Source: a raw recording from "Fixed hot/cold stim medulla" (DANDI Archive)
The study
The authors image neurons in live larval zebrafish by two-photon microscopy while the water flowing past is warmed and cooled, to ask how medulla neurons represent hot and cold. Optical planes are recorded one after another, each during its own run of about the same 18 min temperature sequence.

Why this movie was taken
It is one plane (index 3) of fish 94, 5 days post fertilisation, nac -/-; Elavl3-H2B:GCaMP6s, aimed at the medulla; neighbouring regions may be in view. It was not chosen for what it shows. The single grey panel shows H2B:GCaMP6s in neuronal nuclei; each small spot is a nucleus, brighter when its neuron is active. 171 frames cover 0-1068 s, each a 6.3 s average, so faster events are blurred. Pixels are 0.893 µm. Contrast is fixed (gamma 0.75); no motion or bleaching correction; focus may drift; orientation may be rotated or mirrored. Approximate water temperature: about 24.8 °C at the start; cooling 33-82 s (to 19.5); warming 82-107 s (24.5), 141-167 s (29.7) and 199-230 s (32.9); cooling 329-421 s (19.0); warming 510-547 s (24.5) and 633-666 s (31.2); cooling 741-812 s (25.7) and 871-927 s (19.1); warming 974-1016 s (28.0); cooling 1029-1054 s (25.4); warming to the end (28.0).

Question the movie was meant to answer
Does nuclear fluorescence in this plane change with water temperature, and if so in which cells and when?

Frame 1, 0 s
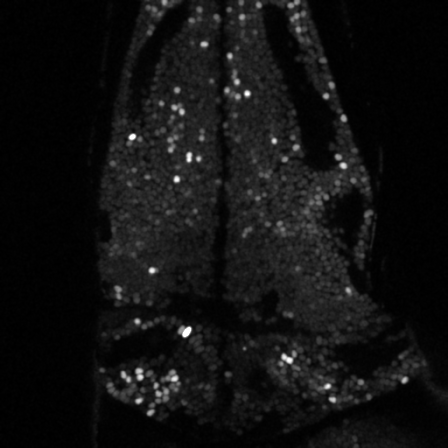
This plane shows the hindbrain of a living larva. The two halves of the medulla flank a dark midline and taper, probably caudally toward the spinal cord. The nucleus-poor band at the broad end probably separates the medulla from the cerebellum, with tectum perhaps just beyond. The nuclei-free lateral spaces are largely neuropil, where axons and dendrites meet; H2B keeps GCaMP6s in the nuclei, so activity there is unseen.

In larval zebrafish, trigeminal and other somatosensory neurons carry temperature information into the hindbrain, where other studies find neurons excited by heating or by cooling, some tracking level and others rate of change. Such circuits help select swims and turns. The coming temperature sequence tests which of these patterns occur here. Nuclear calcium rises and decays over seconds, so individual spikes cannot be resolved.

At about 24.8 °C, before the first cooling, most medullary nuclei are dim. Brighter ones are scattered on both sides of the midline and along the lateral edge, while the putative cerebellum holds a dense bright cluster in one lobe and a very bright elongated nucleus beside neuropil. These neurons may be tonically active, responding to scan onset, or simply expressing more indicator; one frame cannot distinguish these. The halves look unequal, probably because the plane is tilted.

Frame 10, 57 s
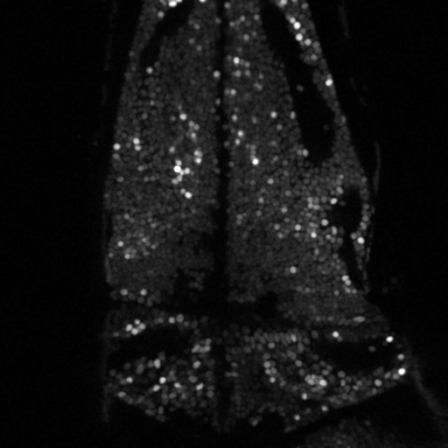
As the water cools from 33 s, some hindbrain neurons become more active while others quieten. One nucleus beside the midline, among several brightening in the caudal medulla, lights up between 25 and 38 s and stays bright; by 50-57 s a lateral patch on the opposite side and nuclei around the other side's lateral neuropil have also brightened. This fits cooling-excited neurons receiving somatosensory input, but spontaneous activity or swimming could also recruit them. Reversal on warming and a repeat at the next cooling would test this.

In the putative cerebellum, a chain of bright nuclei and part of the opposite cluster fade, mostly from 19 s onward. Because the decline begins before cooling, it probably includes recovery from a laser-onset response. The brightest medullary cluster was also already active before cooling.

The tissue settled into a different depth between 0 and 13 s, so the 0 s nuclei, including the elongated one, cannot serve as a baseline.

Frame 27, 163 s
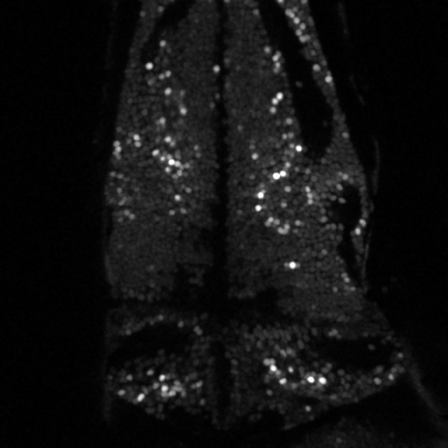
Cold-associated activity peaks late in the first cooling and then recedes, and the second warming recruits a different population. The strongest newcomer is a midline column of nuclei in one putative cerebellar lobe: it is barely above rest at 57 s, lights up from 63 s, rises about threefold by 75 s, and is already falling at 88 s before fading to rest by 107 s. Its partner column hardly responds. The lateral medullary patch and the caudal nuclei beside the midline also peak at about 75-82 s; most have dimmed by 113 s, after warming to 24.5 °C. This reversal supports cooling-excited neurons, though a repeat is still needed, and the column's late start and early decline would also fit a bout of movement.

Between 144 and 163 s, as water warms towards 29.7 °C, nuclei brighten in longitudinal bands in both medullary halves, including a chain medial to the lateral neuropil, while an isolated rostral nucleus becomes much brighter. The bilateral pattern suggests shared heat input or a motor-related network. A nucleus at the neuropil's rostral tip is bright during both warmings (94 and 163 s) and dimmer between them, hinting at sensitivity to rising temperature. However, the tissue shifts in both warming frames, so a depth change could expose different nuclei. The central cluster opposite the chain stays active throughout, so it is not simply cold-driven.

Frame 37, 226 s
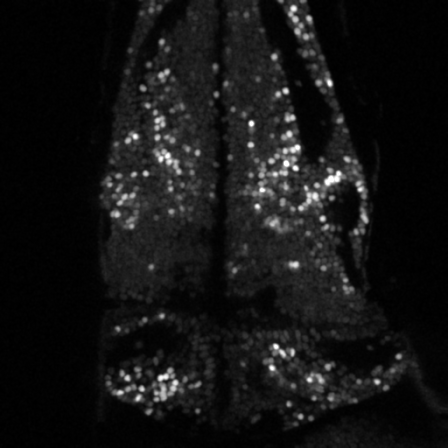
The approach to 32.9 °C recruits far more hindbrain neurons than the 29.7 °C plateau did. Through 163-195 s the active set changes little, though single neurons join, such as one on the neuropil's medial border that is bright by 176-182 s. After warming resumes at 199 s, activity builds over 207-226 s in nuclei caudomedial to the long lateral neuropil, around the smaller lateral neuropil and in both putative cerebellar lobes; a paramedian row emerges by 207-214 s. This staged growth suggests that stronger heat drives additional neurons, perhaps including those preparing escape swimming.

The neuron at the neuropil's rostral tip dims only partly on the plateau and brightens again on rewarming, so it may combine level and rate.

A lateral group on the opposite side lights up abruptly at 226 s. It sits just caudal to the lateral patch that brightened in the first cooling and overlaps its margin, but the nuclei differ: those bright at 75 s are dark now, and most of those bright now were dark then. Hot and cold therefore recruit neighbouring, largely separate cells here. The plane shifts at 195 and 226 s, so the 226 s gains are partly uncertain.

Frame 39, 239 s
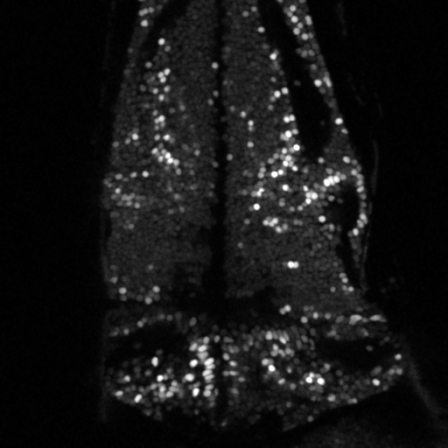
As the water reaches its 32.9 °C peak at about 230 s, the putative cerebellum's midline neurons switch on almost together. At 239 s, paired columns of nuclei along the midline are bright, more strongly on one side, and so are rows on both sides of the border with the medulla. The columns were present but dim at 226 and 232 s, which favours a real calcium rise over a depth change; the border rows are less certain. The stronger column is the one that fired late in the first cooling, and many of the same nuclei take part, so these neurons are not reserved for heat.

The medial medulla is smeared at 232 s, so the larva probably moved just before. Slow nuclear calcium would then report motor or sensory-feedback activity one frame later. A high heat threshold remains possible but would not account for the same column firing near 20 °C.

The lateral group that appeared at 226 s and the cluster in the same cerebellar lobe lose brightness although heat persists, suggesting a brief or adapting response, or sensitivity to warming rate. The main longitudinal medullary bands and the nuclei around the smaller neuropil stay active, more consistent with a sustained heat signal.

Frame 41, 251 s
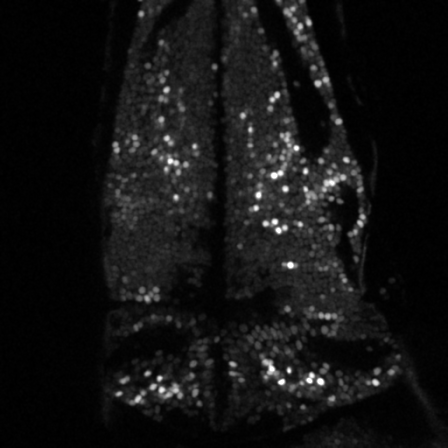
The burst in the putative cerebellum ends while the water stays near its 32.9 °C peak, so these neurons do not simply report temperature level. The paired midline columns dim by 245 s and are faint by 251 s, with many of the same nuclei still recognisable. A gradual fall over about 12 s fits slow calcium clearance after brief firing, and supports either a movement-linked event around 232 s or a response to the end of warming. Two neurons beside the midline on the less active side instead peak at 245 s, so the columns do not act as one unit. The rostrolateral medullary group and the border row in the opposite half, which came on with the burst, fade more slowly: the group peaks at 245 s and both are still well above rest at 251 s. They probably receive longer-lasting drive, as do the deeper clusters in both putative cerebellar lobes, which stay bright.

The medullary bands and the nuclei around the smaller neuropil also partly dim, weakening my earlier sustained-heat reading: adapting neurons are mixed with persistent ones, such as the isolated rostral nucleus. A slight depth change may explain some scattered gains and losses.

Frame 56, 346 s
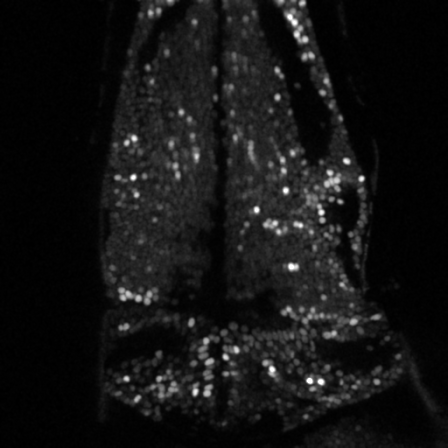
The heat-driven hindbrain network stays active for most of the plateau, then loses much of its activity soon after cooling starts at 329 s. From 251 to 327 s, the neurons running caudomedially from the long lateral neuropil, and the opposite band, remain largely bright, so many do carry a sustained heat signal. By 346 s, at roughly 29 °C, both groups have dimmed, the opposite band most. Some neighbours, and the isolated rostral nucleus, stay bright, which argues for a selective calcium fall. Medial medullary nuclei look streaked at 346 s, as in many frames since 270 s, so repeated small movements may contribute to the blur. The neuron at the neuropil's rostral tip also stays active until 327 s and then dims, so it tracks level more than I suggested.

The midline column on one side of the putative cerebellum relights from 283 s in steady heat, peaks at about 295 s and has halved by 327 s, weakening the end-of-warming explanation; movement or spontaneous drive is likelier, and smeared frames at 270-276 s come just before. From 339 s both columns rise again, and by 346 s the border rows are bright too. The rostrolateral medullary group climbs steadily from 289 s, 40 s before cooling, so cold alone cannot explain it.

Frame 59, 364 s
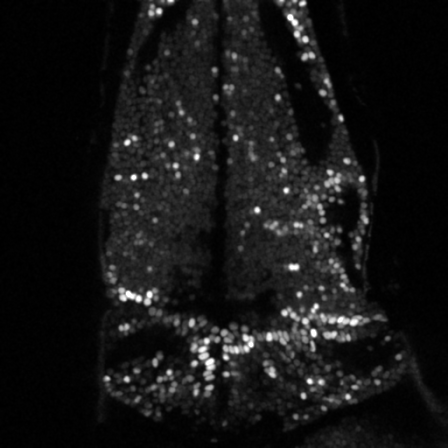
As the water cools through about 27-28 °C, neurons on both sides of the medulla-cerebellum border become progressively more active. The border rows and midline columns strengthen over 352-358 s and stay bright at 364 s, joined by a tightly packed transverse row beside the midline. Many of these nuclei were already visible but dim at 346 s, favouring a calcium rise. The build-up outlasts the burst at 239 s, suggesting continued drive. The water is still warm, so falling temperature is a better candidate than absolute cold. Because the columns also fired in heat, they may instead follow movement or arousal. If this is cerebellum, they are probably granule cells, which combine sensory and motor input.

The chain and bright pair deeper in the same lobe dim meanwhile, as does the transverse medullary cluster, so activity is redistributed. The streaked medullary nuclei sharpen by 364 s yet the heat bands remain weak, supporting a real loss of heat drive, though the returning depth may add some scattered nuclei.

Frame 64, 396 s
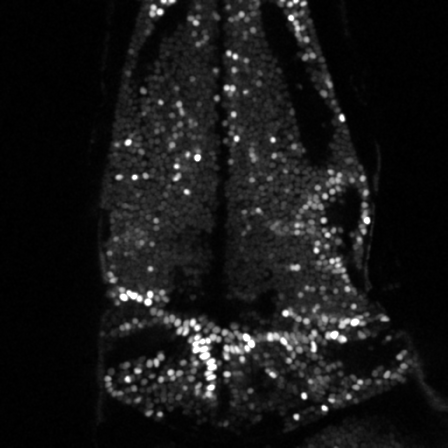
The cooling-associated drive in the putative cerebellum keeps building as the water falls to about 23 °C. In the more active midline column, nuclei already lit at 364 s brighten by 371-377 s and again by 390-396 s, and activity spreads along the border on that side. A brief movement-linked burst would have faded by now, so sustained drive is likelier, though repeated swimming could maintain it. Because cooling is roughly steady, the continued rise may reflect growing cold, adding drive or slow calcium accumulation; the hold after 421 s should help separate rate from level.

Paramedian nuclei in the caudal medulla also strengthen over 383-396 s, a partial repeat of the first cooling's pattern, as does one nucleus lateral to the smaller neuropil, bright from 377 s. Meanwhile a bright pair in the opposite lobe fades by 377 s, and nuclei medial to the long neuropil dim by 383 s. A small shift at 383 s makes some scattered changes uncertain, but the column was rising beforehand.

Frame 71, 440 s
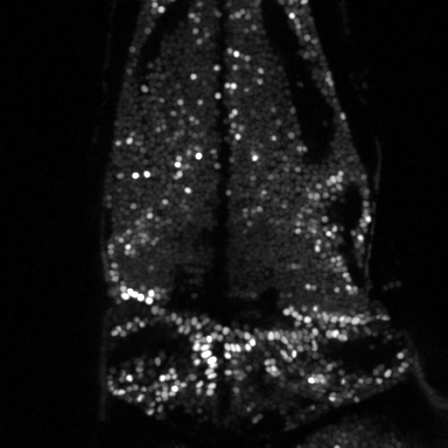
The cold-associated drive in the putative cerebellum stops growing and starts to decline around the end of cooling, while other neurons become more active in the cold. The midline columns and border rows are brightest at about 408-421 s. The transverse row has lost about a tenth of its rise by 427 s and a fifth by 440 s, with the border row close behind; the more active column falls only after 427 s. The water meanwhile holds near 19 °C. That timing favours a falling-temperature component over a purely cold-level signal. The brightest column nuclei reach the display limit, so their exact peak is unsure, but the dimmer partner column turns over at the same time. Much of the column is still lit 19 s into the hold, longer than the fade near 239-251 s, so persistent drive or a slow adapting response is likely.

In the medulla, the lateral patch strengthens from 415 s, and many caudal paramedian nuclei stay bright, repeating part of the first cooling's pattern and strengthening the case for cold-excited neurons. A medial neuron opposite the patch switches on by 427 s and stays bright, whereas one beside the midline flares only at 408-415 s. Nuclei medial to the smaller neuropil dim gradually. A modest depth change probably contributes to the rostral cerebellar gains and losses.

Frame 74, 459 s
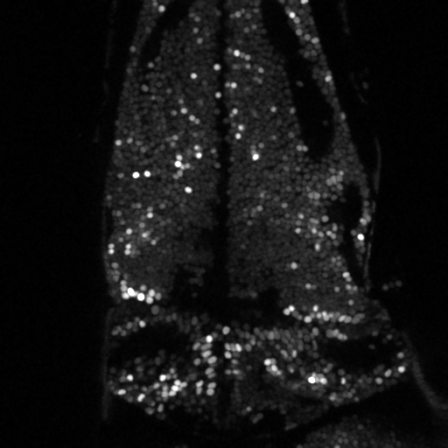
The cooling-linked drive in the putative cerebellum keeps fading while the water holds near 19 °C, so steady cold alone does not sustain it. In the midline columns, the transverse row and the border nuclei on the cerebellar side, the same nuclei dim step by step from 440 to 459 s, which favours falling calcium over a depth change. The decline, still incomplete 38 s after cooling stopped, is slower than the fade at 239-251 s. Their input is probably adapting or responding mainly to falling temperature, although waning movement or arousal would look similar.

Other neurons do not follow. A small cluster deeper in the lobe containing the transverse row brightens by 452-459 s, as does a neuron lateral to the smaller neuropil. The rostrolateral medullary cluster, in the half opposite the transverse row, fades more slowly and stays bright, and many caudal paramedian nuclei do too, consistent with more persistent drive in the cold, though the cluster was rising before cooling began. Scattered swaps in the caudal medulla may reflect a small depth change.

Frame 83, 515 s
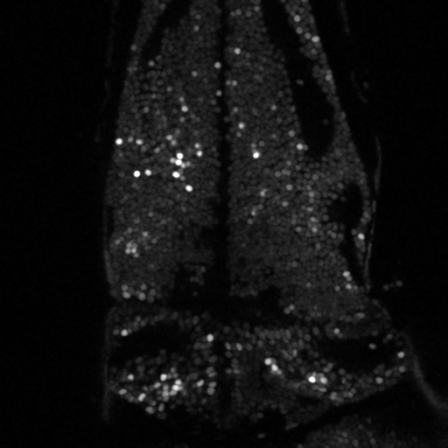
Adaptation to sustained cold now reaches the rostrolateral medullary cluster, the slowest member of the cooling-recruited group. It still holds about 70% of its peak rise at 465 s, when the midline columns, the transverse row and the border row in the opposite half are down to about a third or less. The cluster then dims stepwise through 477-503 s and is weak by 515 s, as is the border row. Most midline-column nuclei fade too, although the one nearest the medulla persists. Because most of this decline happens near 19 °C, before warming starts at 510 s, these neurons do not simply encode cold level. Declining sensory drive is likely, but reduced swimming or arousal would look similar; the cluster's lag suggests a longer-lasting input than the columns receive.

Other neurons last longer. Several caudal paramedian nuclei, the lateral patch and nuclei medial to the smaller neuropil remain visible at 503 s, then look weaker at 515 s. That could be early loss of cold drive on warming, but only about 5 s have passed and the tissue has shifted, so depth may contribute. The mid-medullary cluster stays bright and gains some members at 515 s. Deeper nuclei in both putative cerebellar lobes also persist, suggesting independent drive.

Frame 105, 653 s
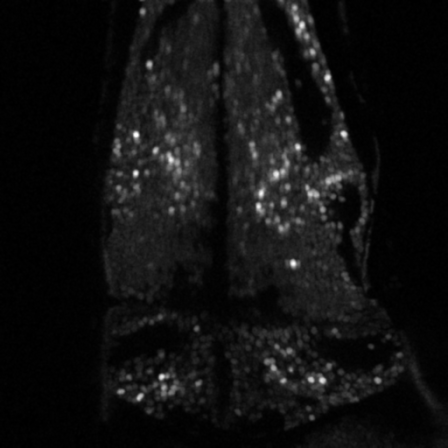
The hindbrain's heat-excited network switches back on during the second warm-up, repeating the pattern seen at 144-163 s. By 653 s, at roughly 28-29 °C, nuclei brighten in both longitudinal medullary bands and along the lateral edge beside the long neuropil, as does the neuron at its rostral tip. This strengthens the case for shared heat drive. Many medial nuclei are streaked, however, so movement or a depth change clouds single-cell matching.

Not every member waits for this warming. Nuclei medial and rostral to the smaller neuropil strengthen gradually over 559-609 s, mostly at a steady 24.5 °C, and the isolated rostral nucleus also brightens before becoming intense at 653 s. They may have a lower threshold or be recovering from cold-induced suppression.

The rostrolateral patch and border rows are nearly dark by 540 s, consistent with loss of cold drive, although depth also shifted. Several paramedian neurons stay bright at 24.5 °C, so they are not strictly cold-driven. The putative cerebellar midline columns remain weak at 653 s, so warming alone does not reliably recruit them.

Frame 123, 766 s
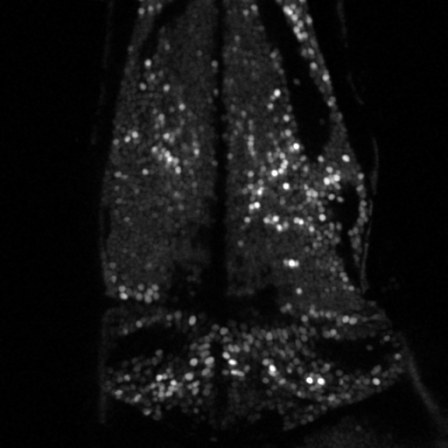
Falling temperature again recruits the putative cerebellum while the water is still hot. One midline column is brighter by 748 s, about 7 s into cooling. By 766 s, at roughly 29 °C, the opposite column, the transverse row and nuclei along the border have joined it. The columns were weak through the 31.2 °C hold, so this repeat of the 346-364 s pattern, now with cooling about 60% as fast and with a weaker response, strengthens a falling-temperature signal over absolute cold. Cooling-triggered swimming or arousal could look the same, and the medial medulla is strongly smeared at 735 s, just before the column lights. The rostrolateral medullary group climbs gradually from about 710 s, before cooling, as it did late in the first hot hold. That slow, repeated climb favours a separate drive that grows with time in the heat over a depth change.

The heat-excited bands are sharply resolved by 672 s, confirming their reactivation. The band medial to the long neuropil and the nuclei around the smaller neuropil stay largely active through 766 s, while the opposite band weakens slightly, perhaps by adaptation. Heat activity at 29-30 °C is somewhat stronger here than it was at the same temperature at 339-346 s, so its earlier loss was probably hastened by faster cooling, movement or depth.

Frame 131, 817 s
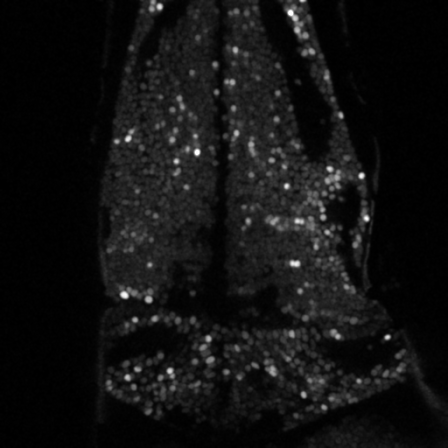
The heat-excited medullary network loses most of its drive as the water cools through about 28 °C. Nuclei medial to the long neuropil, and the diagonal group in the opposite band, are still active at 773 s but weaker by 785 s, and they keep fading through 817 s, when the water is at 25.6 °C. At 28-28.5 °C the bands are about as active as at the same temperature in the earlier, faster cooling, which suits a signal of heat level. A small plane shift at 785 s may exaggerate the abruptness, but the loss persists. Not all share it: the isolated rostral nucleus, a transverse medullary row medial to the smaller neuropil and some cells around that neuropil remain active, so they probably have lower thresholds or other input. The mid-medullary cluster in the opposite half dims with the band.

The putative cerebellar midline columns and transverse row do not build as they did at 364-396 s. They weaken, along with the border row, from about 798 s, before cooling ends at 812 s. Falling temperature alone therefore does not sustain them; slower cooling, warmer water, adaptation or less movement could explain this.

Meanwhile a medial neuron in the opposite half and several caudal paramedian nuclei strengthen, possibly an early cooling response, while the rostrolateral medullary group keeps rising to about 804 s and stays bright.

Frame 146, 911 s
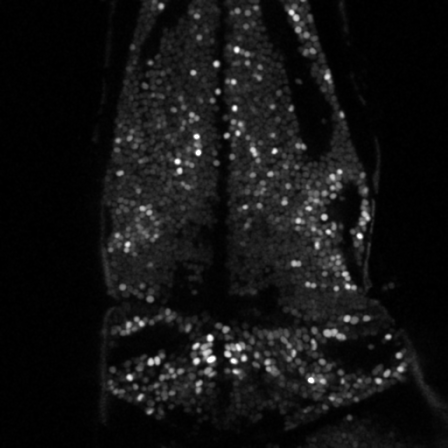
Falling temperature recruits the putative cerebellar midline neurons again, now on both sides. During the 25.7 °C hold their activity decays, and the columns are faint by 867 s. They stay weak at 880 s, 9 s into cooling, then partly brighten by 892 s (about 23 °C) and strongly by 911 s (about 21 °C). The same nuclei were visible but dim beforehand, so calcium has probably risen. The response is already nearly twice that of the 741-812 s cooling, although the water falls only about a fifth faster, so rate alone is a poor explanation; the colder water probably adds drive, and adaptation or swimming could contribute.

Paramedian medullary neurons on both sides brighten at 892 s, in frames where medial nuclei are streaked, and only partly persist, perhaps a movement-related burst. By 911 s the lateral medullary patch and nuclei medial and rostral to the smaller neuropil strengthen, consistent with cold drive. The rostrolateral medullary group and the border row fade during the hold and recover only weakly, so they need not follow the columns; this time they have not come from a hot hold. The transverse medullary row, lit since the heat, also fades and is largely lost by 911 s, so it behaves like a heat-excited group, though depth may contribute.

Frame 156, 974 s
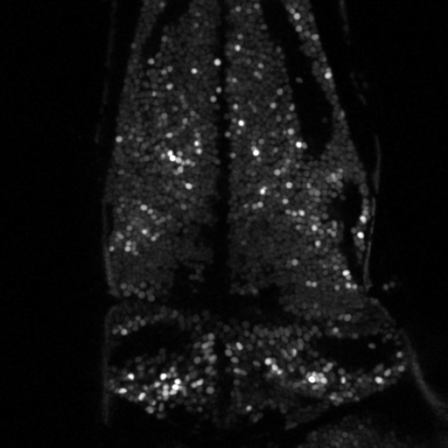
The cooling-linked drive in the putative cerebellum outlasts the end of cooling by different amounts on the two sides, then decays while the water stays near 19 °C. Both midline columns are strong at 924-930 s. The column in one lobe, with its transverse row, peaks at about 923-930 s as cooling ends and dims by 942 s. Its partner instead brightens further in the steady cold, peaking at about 948 s, some 20 s into the hold, and is weak by 974 s, just as warming starts. The final decay repeats the 427-459 s decline and again argues against a simple cold-level signal, but the late second rise shows that falling temperature is not needed at that moment. The staggered peaks suggest partly separate drive to each side, such as a slower cold input or lateralised motor activity.

Activity shifts deeper within the same lobes: a cluster far from the border brightens from 942 s, and a group around an already bright nucleus in the opposite lobe joins by 955-974 s. A similar late rise occurred in the previous cold hold, so these neurons may integrate cold slowly or be released from inhibition.

Around the smaller neuropil, many medial nuclei fade after 942 s, again suggesting adaptation, while the lateral medullary patch partly persists. The mid-medullary cluster brightens abruptly at 974 s, too early to credit to warming; a depth shift may contribute.

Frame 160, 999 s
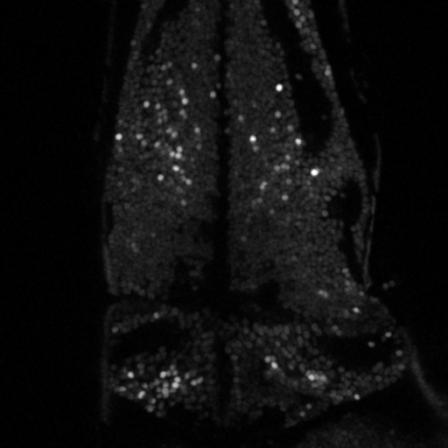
Warming rapidly removes the cold-associated drive and begins to recruit another set of medullary neurons. The lateral medullary patch and the nuclei medial and lateral to the smaller neuropil are still active at 980 s, drop sharply by 986 s and are mostly faint by 993-999 s. Caudal paramedian nuclei dim more gradually. Much of this loss occurs while the water is only about 21-23 °C, so rising temperature may actively withdraw excitation or add inhibition, although movement or a slight depth change could exaggerate it.

Over 993-999 s, single neurons brighten beside the long neuropil's medial border and between the two neuropils. Near the midline, one neuron brightens while its adjacent neighbour fades, favouring real calcium changes. In the opposite band, more caudal nuclei emerge from 986 s. These are candidate warming responses, at only about 24 °C.

The mid-medullary cluster stays strong until 993 s, then weakens, so it does not simply follow warming. Midline columns finish fading, while deeper putative cerebellar clusters persist, partly dimmed.

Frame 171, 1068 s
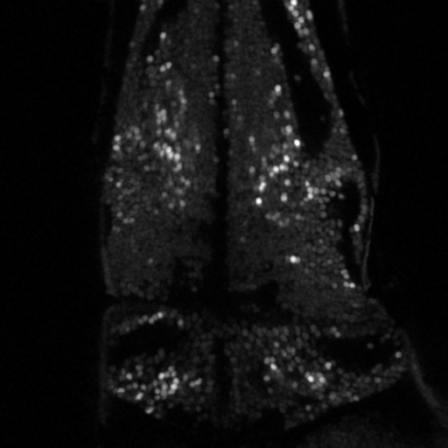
The heat-excited medullary network switches on a third time, at only about 28 °C, but only in part. By 1024 s the neuron at the long neuropil's rostral tip, the chain medial to it and the opposite band are brighter, yet overall the heat-excited cells reach only about 40% of their level in the 31-32 °C holds. Most of the lit cells persist at 1055 s, through the brief cooling to 25.4 °C, suggesting sustained heat drive rather than a pure warming-rate signal, although slow nuclear calcium would smooth a short dip. The isolated rostral nucleus returns by 1011 s and also persists.

Neurons rostromedial to the smaller neuropil strengthen steadily, through the cooling at 1043 s and on rewarming, so falling temperature, accumulated heat drive or movement could recruit them.

The putative cerebellar midline columns barely respond: a few nuclei beside the midline brighten in one lobe at 1049-1055 s, then fade. Medial medullary nuclei are strongly streaked at 1043 s, so the larva probably moved just before, and this flicker may follow the movement rather than the cooling. Falling temperature alone is therefore insufficient; a larger drop, colder water or behaviour may matter. The bright neuron between the neuropils at 999 s is lost by 1011 s as depth shifts, weakening it as a warming candidate.

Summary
Medulla and putative cerebellum neurons, probably fed by trigeminal and other somatosensory input, form partly separate groups that follow heat, cold or cooling.

Warming recruits longitudinal bands in both medullary halves, beside the long neuropil and around the smaller one. They brighten by 163 s, expand by 226 s, stay largely active until 327 s, then dim by 346 s. They return by 653 s, weaken from 779 s and return in part (about 40%) by 1024 s.

Cooling recruits caudal paramedian neurons and a lateral patch (57-82, 396-440 and 911-960 s); the lateral group seen in heat at 226 s consists of different, neighbouring cells. Midline columns in the putative cerebellum, probably granule cells, respond to all three coolings to about 19 °C: one column at 63-94 s, both from 346 s and both from 892 s. They then fade at steady 19 °C or on rewarming. A rostrolateral medullary group and a border row join mainly when the water cools from the hot holds.

The columns also fire in heat (239 and 295 s), and some rises follow a smeared frame, so movement or arousal probably adds to their drive. Others, such as deeper cerebellar clusters, persist across temperatures.

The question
Largely answered for this plane: nuclear fluorescence changes with temperature. The bilateral heat bands are the clearest case. The pattern of lit medullary nuclei is very similar at 251, 290 and 697 s (correlations 0.8-0.9), only partly so near 1060 s (0.5-0.6), and unrelated to that at 440 s. Nuclei chosen for heat responses before 540 s mostly responded again afterwards. Near 28-29 °C their activity is similar on warming and cooling, which suits a heat-level signal. Cold-excited medullary neurons repeat less completely. Columns start while the water is still warm in two coolings, yet respond more strongly when cooling ends near 19 °C (about 8-13 times rest in the stronger column) than near 25.5 °C (about 3-4 times). Falling temperature and cold therefore both seem to count, with adaptation.

A neighbouring plane of the same fish, recorded in a separate run, repeats the heat bands, cold patch and border group, but shows no comparable column burst at 239 s, which favours movement or spontaneous drive for that event. Depth drifts through the recording, and medial medullary nuclei smear in many hot frames. Behaviour was not shown, so sensory and motor causes cannot be separated.

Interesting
1. The two midline columns part company in the last cold hold: one peaks as cooling ends, the other about 20 s later (948 s), and both are weak by 974 s. This could mean partly separate drive to each side or lateralised swimming. I am fairly sure of the timing and unsure of the cause. Cooling ramps of several speeds with tail recording, then paralysis, would separate these.

2. The rostrolateral medullary group depends on thermal history. It climbs late in both hot holds before any cooling, rises strongly as the water cools from them (about 12 and 5 times rest), but only 2-3 times rest in coolings that start near 25 °C. The neighbouring plane shows the same early climb and the same preference for the longest cooling. I am fairly sure of the pattern, not its cause; it may report relief from heat or accumulated heat exposure. Identical coolings after hot holds of varied length would test it.

3. Deeper putative cerebellar clusters brighten as the columns fade, after the first cooling (88-94 s) and late in both cold holds. They may integrate cold slowly or be released from inhibition, but one is just as bright in heat at 226 s, so it is not cold-specific. I am moderately sure of the timing, not the mechanism. Holds of varied length, with the columns silenced optogenetically, would help.

